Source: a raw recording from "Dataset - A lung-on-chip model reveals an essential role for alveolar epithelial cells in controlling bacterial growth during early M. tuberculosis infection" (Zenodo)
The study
The authors infect a lung-on-chip containing alveolar epithelial cells with M. tuberculosis and measure fluorescence intensity over time from image stacks to follow bacterial growth.

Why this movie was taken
It is one of many recordings collected for growth-rate measurement, not chosen for what it shows. Strain, treatment, host species, infected cell type and time since infection are unrecorded. Left: transmitted light, one z-plane (14 of 14 in frames 1-3, 12 in frames 4-8); small fixed rings, if seen, are probably chip membrane pores. Right: same area, maximum projection of 14 planes 5 µm apart. Green: inferred fluorescent bacteria; single rods are unresolved and halos are out-of-focus light. Magenta: second fluorescence channel, label unknown. Area 144 x 79 µm, 0.324 µm per pixel. Eight frames, inferred 4.5 h apart: frames 1-3 cover 0-9 h, then a gap of unknown length, then frames 4-8 cover 18 h. Focus, position and brightness can jump between frames 3 and 4; in frames 1-3 green lies at the stack's end and may look too dim or blurred. Background subtracted; contrast fixed over time.

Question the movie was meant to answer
Does the amount or distribution of bacterial fluorescence change over time at this site, and if so how?

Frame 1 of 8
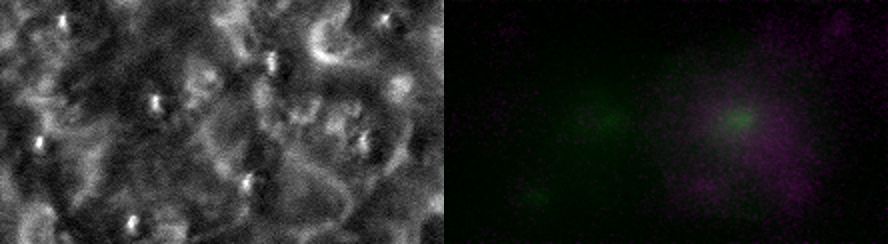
The lung-on-chip rebuilds the air-facing lung surface: alveolar epithelial cells grow as a layer on a porous membrane, and *M. tuberculosis* is added to it. In a real alveolus, the bacteria are inhaled a few at a time and mostly taken up by macrophages, less often by epithelial cells. Inside a host cell, they may be held in check or killed, or they may escape control and multiply, typically doubling in about a day or slower. The recording asks which outcome prevails here, using bacterial fluorescence as a proxy for bacterial mass.

At the start, the bacterial load looks low and localised. One compact focus dominates, its core roughly the width of a single cell, and one or two much fainter patches lie some tens of micrometres away. The blur hides individual rods, and because the bacteria sit at the end of the imaged stack, their true number could be higher than the dim signal suggests.

The second, unidentified label spreads diffusely around and beside the main focus over more than a cell's width. It may mark a host cell holding the bacteria, but the overlap is only in projection. Transmitted light shows rounded, curved cell borders in a crowded layer, and nothing yet identifies the infected cell or shows that it is damaged.

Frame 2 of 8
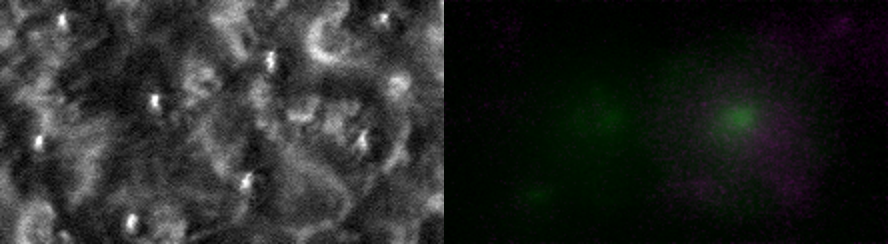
The bacteria have stayed put over these 4.5 hours, and their fluorescence has risen at all three sites: by roughly 30% at the main focus, 20-25% at the middle patch and somewhat less at the smallest. No new focus appears between them. This fits multiplication in place, probably with daughter bacteria remaining clumped, as *M. tuberculosis* often does because its waxy envelope makes cells stick together. With doubling in about a day, though, mass should rise only some 15% in this time. A rise of this size would mean doubling in about half a day, which the fastest-growing bacteria do reach in mouse macrophages [PMC9600446], or an added contribution from stronger reporter expression or bacteria shifting toward the imaged planes. One step cannot separate these, so growth is not yet established.

The second label beside the main focus drops by about a quarter, while its more distant patch loses only about a tenth, so loss or movement of label near the bacteria may add to any bleaching. The surrounding cells keep their borders and positions apart from small changes in texture, so no host-cell rounding, detachment or lysis accompanies the bacterial change.

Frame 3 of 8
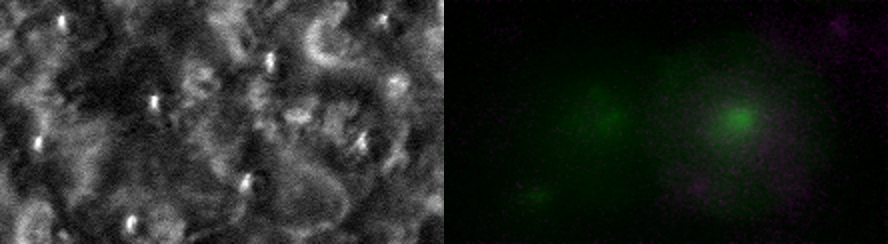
All three bacterial sites gain about another quarter in fluorescence without moving, so the rise continues at much the same pace across the three time points. The middle patch and the small one farther off brighten in step with the main focus, and no bacteria appear between them. This is what clumped bacteria multiplying in place would look like, probably confined by a host cell or held together by their waxy envelopes. A steady rise is harder to blame on random flicker, but its similarity across separate sites also leaves room for a shared cause, such as a slow shift in depth or stronger reporter expression.

The second label fades further beside the focus as the bacterial signal rises, so a general gain in brightness is unlikely. The core of its distant patch hardly changes over the same step, although the dimmer label around it fades too, so bleaching and local loss of label both remain possible.

Refractile material overlying the focus becomes more compact, and a curved cell border nearby grows less distinct, while the likely membrane pores stay sharp and fixed. Host cells here are probably rearranging their contents or edges, but the change shows neither cell death nor a response to infection.

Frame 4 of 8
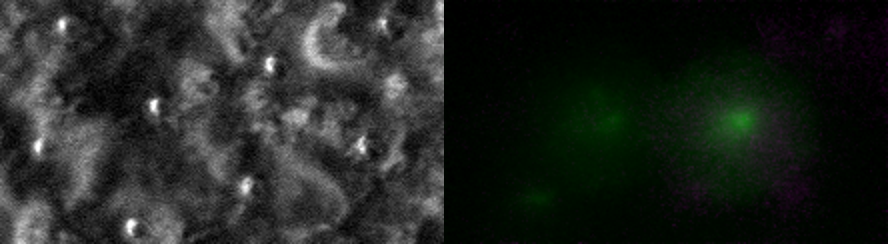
The bacteria still occupy the same three sites after the gap, so the infection has neither spread visibly across this patch nor been cleared from any site. Fluorescence is only about 5% higher at the main focus and middle patch and unchanged at the smallest, much less than the gain of about a quarter in each earlier 4.5 h step. The outer part of the main halo has shrunk, as expected when bacteria lie closer to the sampled focus. The new stack position therefore probably altered the recorded brightness, and this step shows neither a growth rate nor a pause in growth. The elongated middle and distant patches keep the shapes they had before the gap, and with the fixed positions this suggests clumped or cell-confined bacteria.

The host layer is also largely unchanged: the curved cell edges and the refractile material over the main focus are still recognisable, with softer detail that the new plane could explain. The infected area therefore shows no obvious detachment or collapse. The second label is weaker both near the focus and in its distant patch, which again points to changed imaging and gives no clear evidence of a host response.

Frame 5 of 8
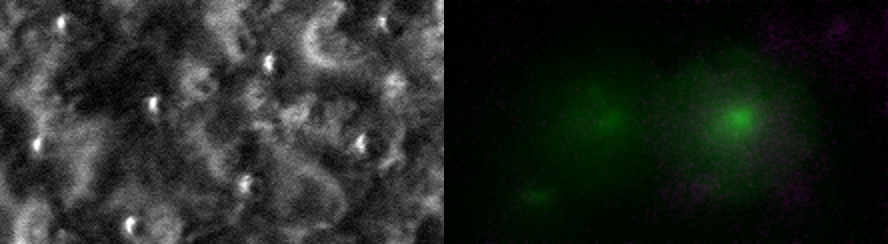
The bacteria at all three sites gain close to 30% in fluorescence over these 4.5 hours: the main core and its glow on every side, the middle patch and the small distant one alike. The stack is apparently now positioned consistently, so this is better evidence for growth in place than the step across the gap. Daughter cells adding to a clump, probably inside a host cell or bound by their waxy envelopes, would brighten it this way. The second label's distant patch also recovers some brightness over the same step, however, so part of the gain may be shared imaging rather than new bacteria.

The main focus moves less than a micrometre, much as the membrane pores do, so this is drift and the bacteria have not travelled. Nearby host cells keep their curved edges, and the refractile patch over the main focus is slightly larger, with no lysis or detachment that would release bacteria. Beside the focus, the second label stays weak and patchy.

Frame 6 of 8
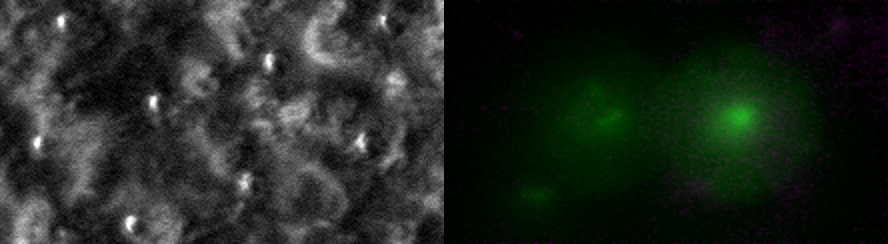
The bacteria at all three sites probably add mass where they sit, extending the rise. The main core gains about a fifth and the middle patch about 30%, while the smallest gains only about a tenth, the first clear sign that the sites may grow unequally. At the main site the peak brightens as the core broadens slightly, and the halo strengthens all round, as expected if new daughter cells pack around an existing clump and raise its total emission. Simple defocus would widen the core but dim its peak, which does not happen. A depth shift could still enlarge the halo in the projection, and a shared rise in reporter expression would also fit.

No separate new focus appears, although a very faint streak some 40 µm from the main site, just detectable earlier, is becoming clearer.

A host cell next to the main focus now shows a more complete, rounder outline, and the refractile patch over the focus has grown by about a third. The cell may be changing shape or height as the bacterial clump enlarges nearby, although nothing shows that the clump causes it. Its neighbours keep their borders, and the second label stays weak, so bacterial gain still comes without visible lysis or detachment.

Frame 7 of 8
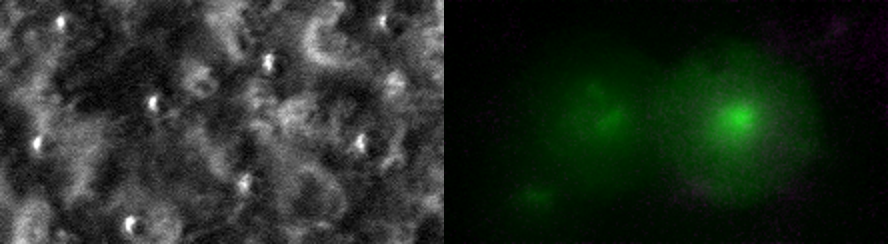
The bacteria at the main site probably keep multiplying within the same clump, and this step, about 35%, is larger than the last. The core is brighter at its peak while its halo also strengthens all round, so total emission has risen rather than being redistributed by blur. Daughter cells stacking above and below one another would do this, since a projection shows a thicker clump largely as brighter. The gain exceeds the roughly 15% expected from daily doubling, so the bacteria are dividing faster than that, or stronger reporter expression or a depth shift is adding to it.

The middle patch gains about 25-30%, in its streak and in the fainter signal beside it. The smallest patch gains a little over a fifth, so it is growing too, but more slowly than the other two. No new focus links them.

The refractile patch over the focus spreads sharply and merges with material beside it, so the host-cell contents or surface there are being reorganised where the bacteria brighten. The neighbouring cell keeps its rounder outline, which now looks like a lasting change of shape. The other cells hold their places, with no visible lysis. The second label beside the focus has stopped fading and rises slightly over the core, where some bacterial light may be leaking into its channel.

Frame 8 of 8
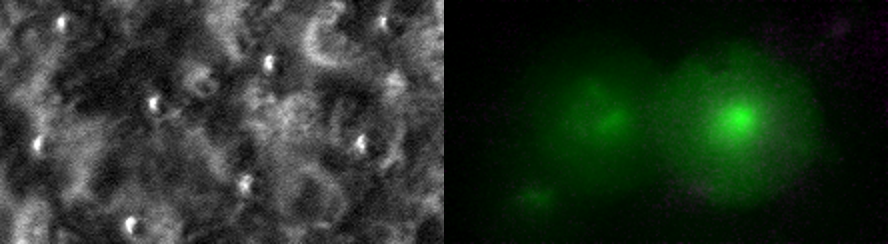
The bacteria end the movie with another rise of about 30% at the main site and middle patch, and slightly less at the smallest. The main core is brighter and about 10.5 µm across, up from roughly 9 µm after the gap, and its halo strengthens again. Brightening of peak and surroundings together over successive frames best fits a clump thickening as its members divide, although reporter expression or a depth shift could still add to it. The middle patch's streak brightens along with its diffuse surroundings, so its gain is not just glow from the main site.

The refractile material over the focus is now smoother and at least twice as extensive as just after the gap, so host material is being rearranged where the bacteria gain most. The neighbouring cell keeps its rounded outline, and the layer stays in place without visible lysis.

Over the last 18 h, fluorescence rises nearly threefold at the main and middle sites and about twofold at the smallest, an apparent doubling in about 12 h for the first two and 16-18 h for the third, if the inferred frame interval holds. The distribution stays fixed at the same sites. That suggests local growth without spread, probably within host cells, whose identity remains unknown. The pace is near the fast end reported in mouse macrophages, and also close to that of bacteria on dead-cell debris [PMC9600446], so it cannot show whether these lie inside cells.

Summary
The lung-on-chip places alveolar epithelial cells on a porous membrane and exposes them to *M. tuberculosis*. Bacteria that survive host defences can multiply slowly, and daughters often stay clumped because their waxy envelopes adhere or a host cell confines them. Here bacterial fluorescence began dim, with one main focus and two fainter patches (0 h, frame 1), and rose by about 45-65% at the three sites by 9 h (frame 3). After a gap of unknown length, the same sites remained, little brighter. Over the next 18 h (frames 4-8) the main and middle sites rose nearly threefold and the smallest about twofold. No separate bright focus appeared; one very faint streak, just detectable early, became clearer.

From frame 4 on, refractile material over the main focus spread and a neighbouring cell took on a rounder outline that it kept, but the layer stayed in place without visible lysis or detachment. The second label faded through the early frames, then stayed weak. The simplest reading is multiplication within fixed, probably cell-held clumps. Whether the bacteria lie inside cells, and in which type, is unknown.

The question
Largely answered for fluorescence, partly for growth. Bacterial fluorescence increases at every site while its distribution stays fixed. Frames 4-8 give the best evidence: imaging appears consistent, each step adds about 20-35% at the main focus, and its core and surroundings brighten together. The apparent doubling time is about 12 h at the main and middle sites and 16-18 h at the smallest, assuming 4.5 h steps. Frames 1-3 rise at a similar pace but may underestimate signal at the stack's end, and the step from 3 to 4 cannot give a rate. The broad halo is mostly out-of-focus light, so it does not show bacteria spreading. A maximum projection also does not sum bacterial mass, so true doubling times need intensity measured through the stacks. This pace is faster than the median of about 28 h in mouse macrophages, though the fastest bacteria there, and those on dead-cell debris, double in about 13 h [PMC9600446]. Reporter expression, illumination or slow depth shifts could contribute to the rise.

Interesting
First, the smallest site gains more slowly than the other two, which rise in proportion to each other despite very different brightness. Bacteria there may divide more slowly, be restrained by their host cell or lie less favourably in depth. Confidence is fairly high for the difference, low for the cause. Measuring each site through the stack, with a constitutive reporter, a replication reporter and host-cell markers, would separate these.

Second, the second label beside the main focus loses more than half its signal, while its distant patch loses about a quarter to two fifths. Bleaching or general label loss can explain a shared part, but the larger loss beside the bacteria suggests a local cause as well, such as a host cell losing label, moving in depth or dying. Confidence is high for fading, moderate for its unevenness, low for any link to infection. Uninfected fields and reduced exposure would test it, alongside a viability dye.

Third, the refractile material over the main focus at least doubles in extent as the bacteria there brighten. It could be a growing clump filling its host cell, or rearranging or dying host cells; material elsewhere also shifts, so confidence in a link is low. A membrane marker with a viability dye would tell.

Fourth, the middle patch holds a streak several micrometres long that keeps its position and orientation from frame 1 while brightening. It could be aligned bacteria in a small cord, which form inside alveolar cells and macrophages in other lung-on-chip work [PMC10642369], or bacteria confined in an elongated compartment. Confidence is low, since rods are unresolved. Confocal or electron microscopy with membrane and lysosomal markers would distinguish them.

